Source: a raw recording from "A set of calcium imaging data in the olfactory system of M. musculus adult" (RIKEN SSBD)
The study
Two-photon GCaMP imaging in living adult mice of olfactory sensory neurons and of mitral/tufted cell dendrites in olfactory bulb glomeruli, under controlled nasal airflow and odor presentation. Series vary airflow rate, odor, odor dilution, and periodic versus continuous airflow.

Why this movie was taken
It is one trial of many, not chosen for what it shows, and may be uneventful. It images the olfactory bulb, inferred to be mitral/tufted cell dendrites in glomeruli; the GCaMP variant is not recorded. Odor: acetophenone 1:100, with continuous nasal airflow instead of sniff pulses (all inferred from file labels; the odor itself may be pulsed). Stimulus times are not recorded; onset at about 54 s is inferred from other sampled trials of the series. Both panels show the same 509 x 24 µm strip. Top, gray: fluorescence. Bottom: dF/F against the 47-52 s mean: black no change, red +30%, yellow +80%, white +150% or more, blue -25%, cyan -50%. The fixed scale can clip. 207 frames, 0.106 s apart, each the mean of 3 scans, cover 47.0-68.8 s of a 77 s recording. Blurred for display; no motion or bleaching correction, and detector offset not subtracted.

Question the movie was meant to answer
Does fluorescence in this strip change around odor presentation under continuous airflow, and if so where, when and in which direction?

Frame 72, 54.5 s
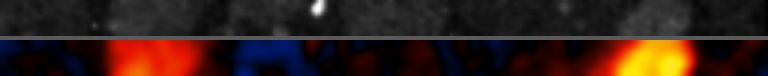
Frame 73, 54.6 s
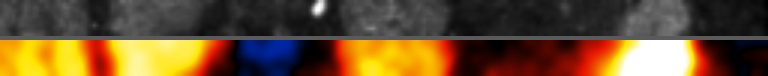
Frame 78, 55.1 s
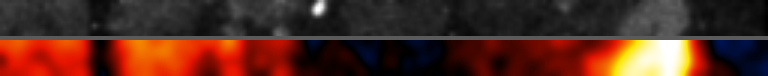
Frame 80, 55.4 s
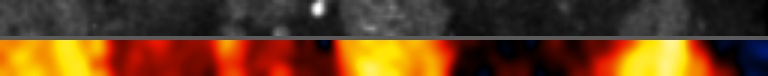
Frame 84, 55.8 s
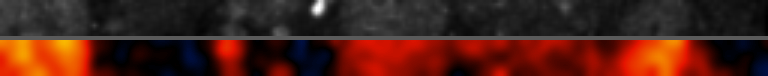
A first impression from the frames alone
The first two responders flip from excitation to long suppression, and the stronger one does not recover. Seen: both tufts light first, at 54.5 s. The far one is the more sustained and exceeds the +150% ceiling; the nearer one peaks near 100%. Both then sink to about -25% while other glomeruli keep bursting. The nearer recovers by about 66.4 s, but the far one is still near -22% at 68.8 s, about 8 s after bursting ended. The low areas match the tuft outlines. Known: sensory neurons can adapt or enter depolarisation block under strong steady odor. Inference: the glomeruli with the most sensitive receptors may lose their sensory input, including resting or airflow-driven input, so the strongest initial drive gives the longest silence. Continuous airflow, by removing clearance between sniffs, could favour this. Lateral or presynaptic inhibition remains possible. Two glomeruli cannot establish a rule.

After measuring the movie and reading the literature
First glomeruli to respond fall silent afterwards
In one odor trial, the two smell-processing clusters that lit up first soon went dimmer than before the odor while four neighbours kept pulsing, and one of the two stayed dark and quiet until the clip ended, for a reason this movie cannot show.

What could not be tested comes first: no repeat trials, blanks, dilutions, pulsed-airflow trials or sensory-terminal movies were available, and the source paper could not be read. The cause is therefore open. The proposed rule, that the strongest start gives the longest silence, was tested across six excited outlines and is not supported.

What is seen is clear. During the inferred acetophenone presentation, four of six excited outlines burst together at about 1.65 Hz from 54.8 to 60.4 s. The other two, near and far, switch on one frame earlier, at three of four thresholds tested, rise once and decay. Both lie below baseline in every frame between 57.0 and 60.2 s. Near recovers at about 66 s and ends above baseline; far remains at its floor to 68.8 s, where the clip, but not the recording, ends.

The dip is not a display effect. The landmark holds within 1% after the odor and moves no more than about 0.2 um, and puncta closer to far change by only -4 and -12%. Far also loses its shared local fluctuation even after allowing for its lower brightness, 1 of 7 outlines to do so. Near does not. Depth remains uncertain, between about -23% and -70%, because the detector offset is unknown.

Several measurements go against a story about early responders alone. Mid and C also sink by over 30% after their bursts; the right-hand outline dips without being excited; L, with the largest odor-period mean, hardly dips. A stripe inside far keeps bursting during the odor. A spot at far's edge starts a frame late, bursts to the end, and is then as dark for as long as far.

Reduced excitatory input to strongly driven tufts is my leading inference, at about 45%. Glutamate imaging in the nearest paper opened showed stronger adaptation at higher concentration, biphasic responses, and suppression usually paired with falling glutamate (PMC8059884); prolonged odor can habituate glomeruli peripherally (PMC4585128). Inhibition within the bulb is a serious rival (PMC11908152, PMC8474650), as is after-suppression in the mitral/tufted cells themselves, which the late-bursting spot favours.

Excitation followed by suppression is known. What is left is a single tuft, in a single trial, whose ongoing activity appears lost for over seven seconds after the odor-driven bursts stopped.

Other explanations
1. Inter- or intraglomerular inhibition, about 30%. For: right is suppressed without excitation; C falls (-21% at f73) before it fires; PMC11908152 models strong inhibition of high-affinity glomeruli; PMC8474650 finds output adapting with stable input. Against: far stays at its floor >7 s after bursting ends, though slow inhibition is not excluded.
2. Mitral/tufted after-suppression (afterhyperpolarisation, recurrent inhibition) after strong excitation, about 18%. For: mid and C undershoot after bursting and recover by about 65 s; the spot at x 702 bursts to the end and then stays silent; far steps down further when bursts end. Against: L has large drive and almost no undershoot; near and far sink while odor is still driving others.
3. Receptor-level suppression or odor lingering at the receptor: a variant of the main explanation that cannot be separated.
4. Motion, focus, bleaching, offset or display, about 3%. Against: stable landmark and puncta, tuft-shaped dips with different time courses, near recovering while far does not. Offset alters depth, not sign or duration. The landmark lies about 200 um from far, so a local focal change at far is excluded only by the nearer puncta.
5. Spontaneous state change without odor, about 4%: no blank trial to exclude it; timing makes it unlikely.

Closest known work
Nearest opened paper: PMC8059884 (passages). Same: glutamate onto mitral/tufted dendrites (with calcium in the same glomerulus) adapts over seconds, more at higher concentration; biphasic in 26/748 and purely suppressive in 54/748 glomerulus-odor pairs; rhythmic and tonic glomeruli coexist. Differs: repeated inhalation or awake sniffing, 3-4 s odor. Left as new here: one tuft with lost fluctuation for >7 s after odor end, not described in the passages I read.
PMC4585128 (opened): 30 s odor habituates glomeruli for minutes, peripherally; tests later responses, not an undershoot.
PMC11908152 (opened): sensitive mitral/tufted glomeruli decline with concentration, by inhibition and explicitly not rapid adaptation.
PMC8474650 (opened): bulb output adapts while input stays relatively stable.
PMC12236928 (opened): earliest glomeruli robust, later ones suppressed within a sniff, the opposite order.
PMC6597857 (opened): sniff-linked suppression; detection depends on baseline activity.
PMC7335155 (opened): mixture antagonism at receptors, not a single-odor test.
PMC6666444 (Lecoq 2009), PMC7406285 (Eiting 2020) and PMC6474342 (Economo 2016): tried, not in the open collection.

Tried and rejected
Rejected: duplicate frames; gross drift, focus or bleaching. Registration on puncta at x 85-125 gave impossible shifts as nearby tufts changed brightness and was discarded. Rejected: that only the first two tufts dip (4 of 6 do after the odor). Rejected: my earlier statement that fluctuation is lost in the dipping tufts generally; after normalising for brightness it is lost only in far, not near. Not supported: drive or latency predicting dip (n=6). Rejected: persistent darkness being exclusive to early responders (spot at x 702). No consistent 1.65 Hz rhythm before or after the odor.
Could processing have made it? The dF/F panel is relative to 47-52 s with offset left in and a blur, so it can dilute depth and blur edges; grey contrast exaggerates depth. Neither makes a dip with tuft shape and tuft-specific timing. Averaging three scans limits onset order to about 0.1 s. The clip ends at 68.8 s of a 77 s recording, so later recovery of far could be missed: 'does not recover' means only within the clip. A strip 24 um high sees only part of each glomerulus.

